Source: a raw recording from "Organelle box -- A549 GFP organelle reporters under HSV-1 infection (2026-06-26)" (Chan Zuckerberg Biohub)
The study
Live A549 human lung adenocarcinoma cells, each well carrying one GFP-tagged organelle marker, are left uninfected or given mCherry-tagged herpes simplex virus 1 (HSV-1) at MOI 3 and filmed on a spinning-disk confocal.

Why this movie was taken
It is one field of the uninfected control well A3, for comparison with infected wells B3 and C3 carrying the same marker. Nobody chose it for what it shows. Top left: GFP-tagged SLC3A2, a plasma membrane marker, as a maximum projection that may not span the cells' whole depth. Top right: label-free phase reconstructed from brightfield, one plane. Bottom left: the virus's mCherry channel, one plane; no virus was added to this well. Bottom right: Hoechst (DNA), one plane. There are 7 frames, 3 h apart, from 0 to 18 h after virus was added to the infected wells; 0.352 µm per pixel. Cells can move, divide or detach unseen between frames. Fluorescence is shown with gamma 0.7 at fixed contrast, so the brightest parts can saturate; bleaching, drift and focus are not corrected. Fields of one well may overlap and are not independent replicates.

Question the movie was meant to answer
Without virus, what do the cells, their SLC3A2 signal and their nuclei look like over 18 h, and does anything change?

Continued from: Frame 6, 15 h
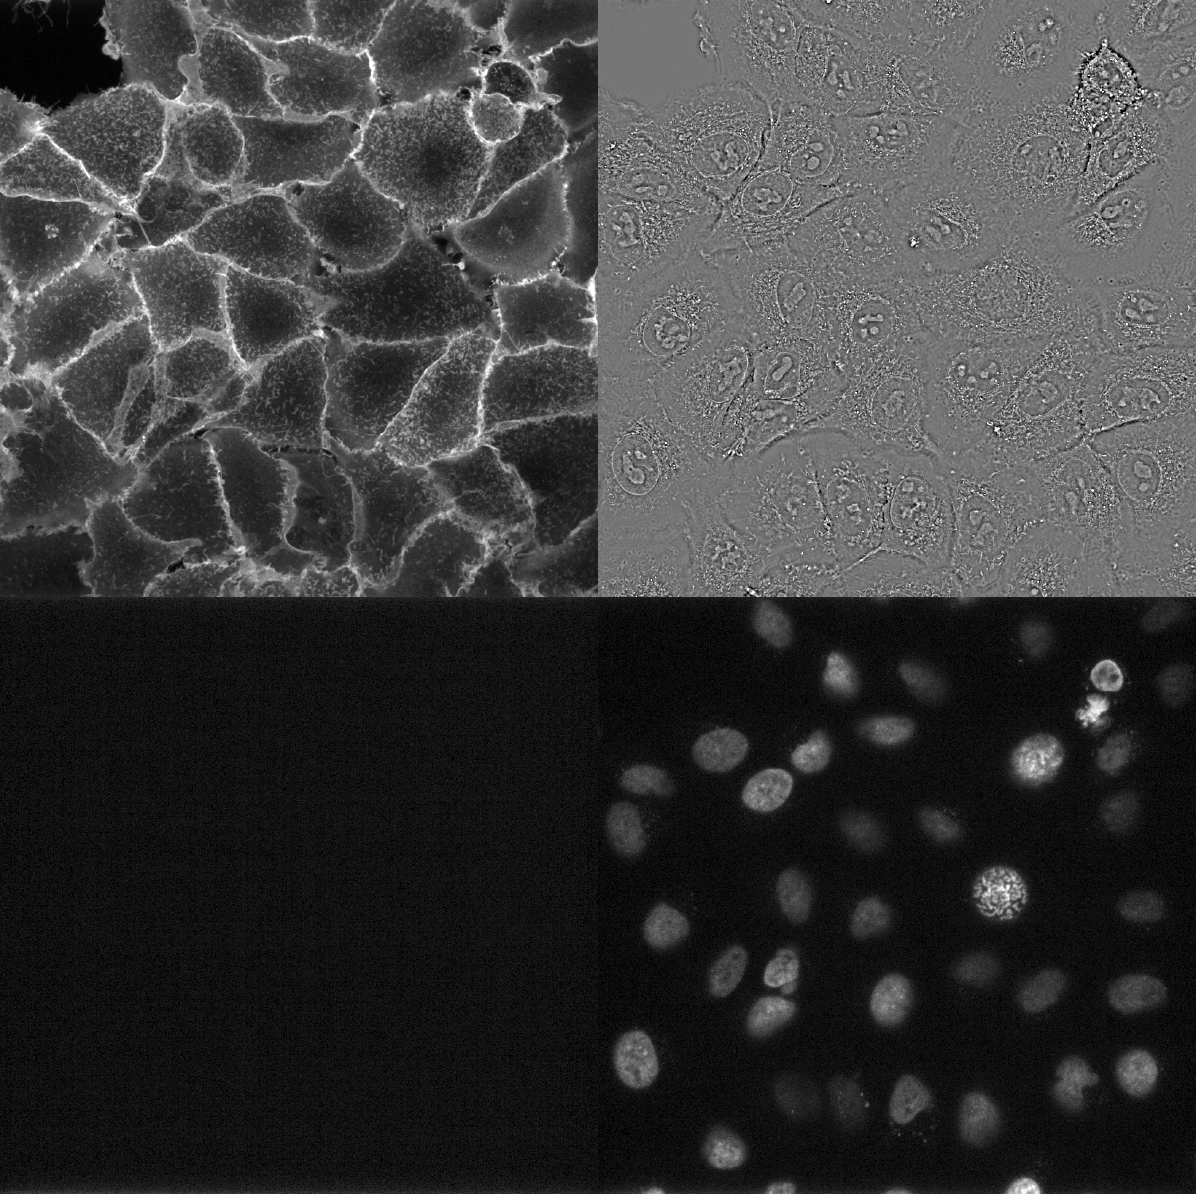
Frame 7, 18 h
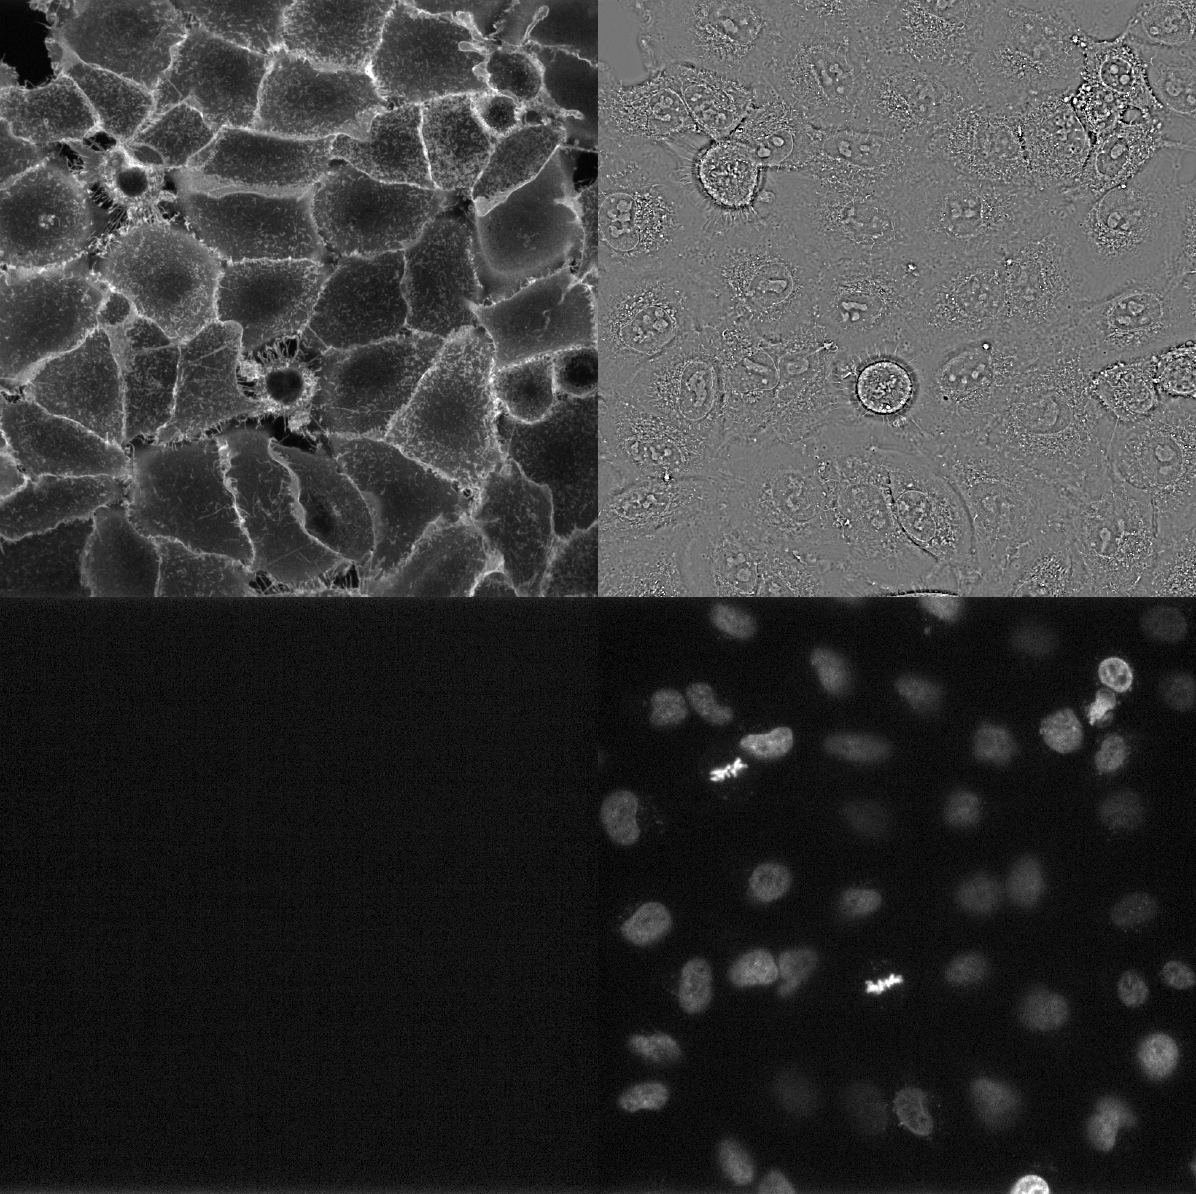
The uninfected population is dividing briskly even as the layer becomes nearly continuous. The prophase cell has almost certainly divided: two nuclei now sit side by side in flat cells with a new SLC3A2-lined border. A large cell above it, with a coarsely textured nucleus at 15 h, has probably divided too. At lower left, one large nucleus of about 240 µm² has been replaced by two of about 120 µm² on either side of another new border, almost certainly a further division. Near the right edge, two compact, granular cells with small nuclei replace one spread cell, probably daughters still respreading.

Two more cells, at left and centre, have rounded up with edge-on metaphase plates. Retraction fibres still link them to the surrounding layer, so the small gaps beside them probably reflect mitotic withdrawal rather than lasting loss of adhesion. Elsewhere, cells have nearly covered the upper-left open substrate.

The upper-right DNA persists but is dimmer and less scattered. The neighbouring rim-bright nucleus now lies in a less contracted cell with clear nucleoli and bulbous SLC3A2-lined protrusions at its margin, so that cell is probably alive and partly respreading. mCherry remains at background. Mitotic rounding, crowding, a lobed nucleus and a locally abnormal or dying cell therefore all occur here without virus.

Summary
Uninfected A549 cells spread, migrate and divide until loose islands become a nearly continuous layer. Cell cover rises steadily from about 63% of the field at 0 h to 81% at 6 h and 99% at 18 h, with SLC3A2 marking the plasma membrane throughout. Nuclei in the field rise from about 25 to about 45, through division plus probably some immigration. Clumped mitotic chromatin at 0 h gave two daughters by 3 h. Metaphase-like and late-anaphase/telophase cells at 6 h, two mitotic neighbours at 12 h, a prophase at 15 h and two metaphases at 18 h show that cycling continues as space fills; further divisions were completed between frames, probably two by 6 h and several by 18 h. Dividing cells withdraw and round but leave SLC3A2-positive retraction fibres. Later frames show respread cells and renewed contacts, so the gaps mitosis opens are temporary. Migrating and spreading cells bridged the islands by 9 h, narrowed the enclosed gap to slits by 12 h and mostly closed it by 15 h. Only the far upper-left corner remains clearly open at 18 h. One cell with fragmented DNA persists; it may be dying or may have a multilobed nucleus.

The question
Yes, the control changes, and the movie answers this clearly in description but only partly in quantity. SLC3A2 stays at the plasma membrane, moving from spiky islands with free edges (0 h) to mostly flat cells outlined by contacts (15–18 h). Most nuclei remain smooth and oval with nucleoli. Mitotic chromatin appears at 0, 6, 12, 15 and 18 h. One left-edge nucleus is bilobed at 3 h, and one lower-right nucleus is notched at 9 h and lobed from 12 to 18 h. mCherry stays at background in all frames. Rounding, bright rims, gaps and DNA condensation therefore need no virus. Two other fields of this well also fill in, to 97–98%, whereas in infected fields from B3 and C3 cover falls to about 40% by 18 h as mCherry rises; lasting rounding and widening gaps are what separate infection from this baseline. Incomplete depth, single-plane Hoechst, possible bleaching and fields from only one control well prevent firm claims about SLC3A2 abundance or rates.

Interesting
1. The fragmented DNA persists for 18 h inside a small, SLC3A2-rimmed cell. It scatters most widely at 6 h and is dimmer by 18 h, while the cell outline shrinks only after about 12 h. It could be a slowly dying cell, an engulfed cell or a living cell with a multilobed or micronucleated nucleus; another field of this well holds a spread cell whose nucleus stays surrounded by small DNA bodies. No explanation is secure. Z-stacks with caspase, LAMP1 and nuclear-envelope reporters would distinguish these.

2. Faint Hoechst puncta lie outside some nuclei; beside one dim lower-island nucleus they recur in all frames. They could be dye in lysosomes, mitochondrial DNA, DNA debris or mycoplasma. The puncta are fairly clear; their origin is unknown. Test with mycoplasma PCR and lysosomal and mitochondrial co-labels.

3. Newly divided nuclei are usually dim. In the mid-field, right-edge and lower-island divisions, each daughter's single-plane Hoechst signal is less than half of its mother's, and the lower-island pair dims further from 9 to 18 h. Halved DNA, flattening and position outside the plane probably explain most of it; dye loss or bleaching is possible, since ABCG2 exports Hoechst in other work (PMC5381900). Confidence in any one mechanism is low. Volumetric imaging, an H2B reporter and ABCG2 inhibition would separate these.

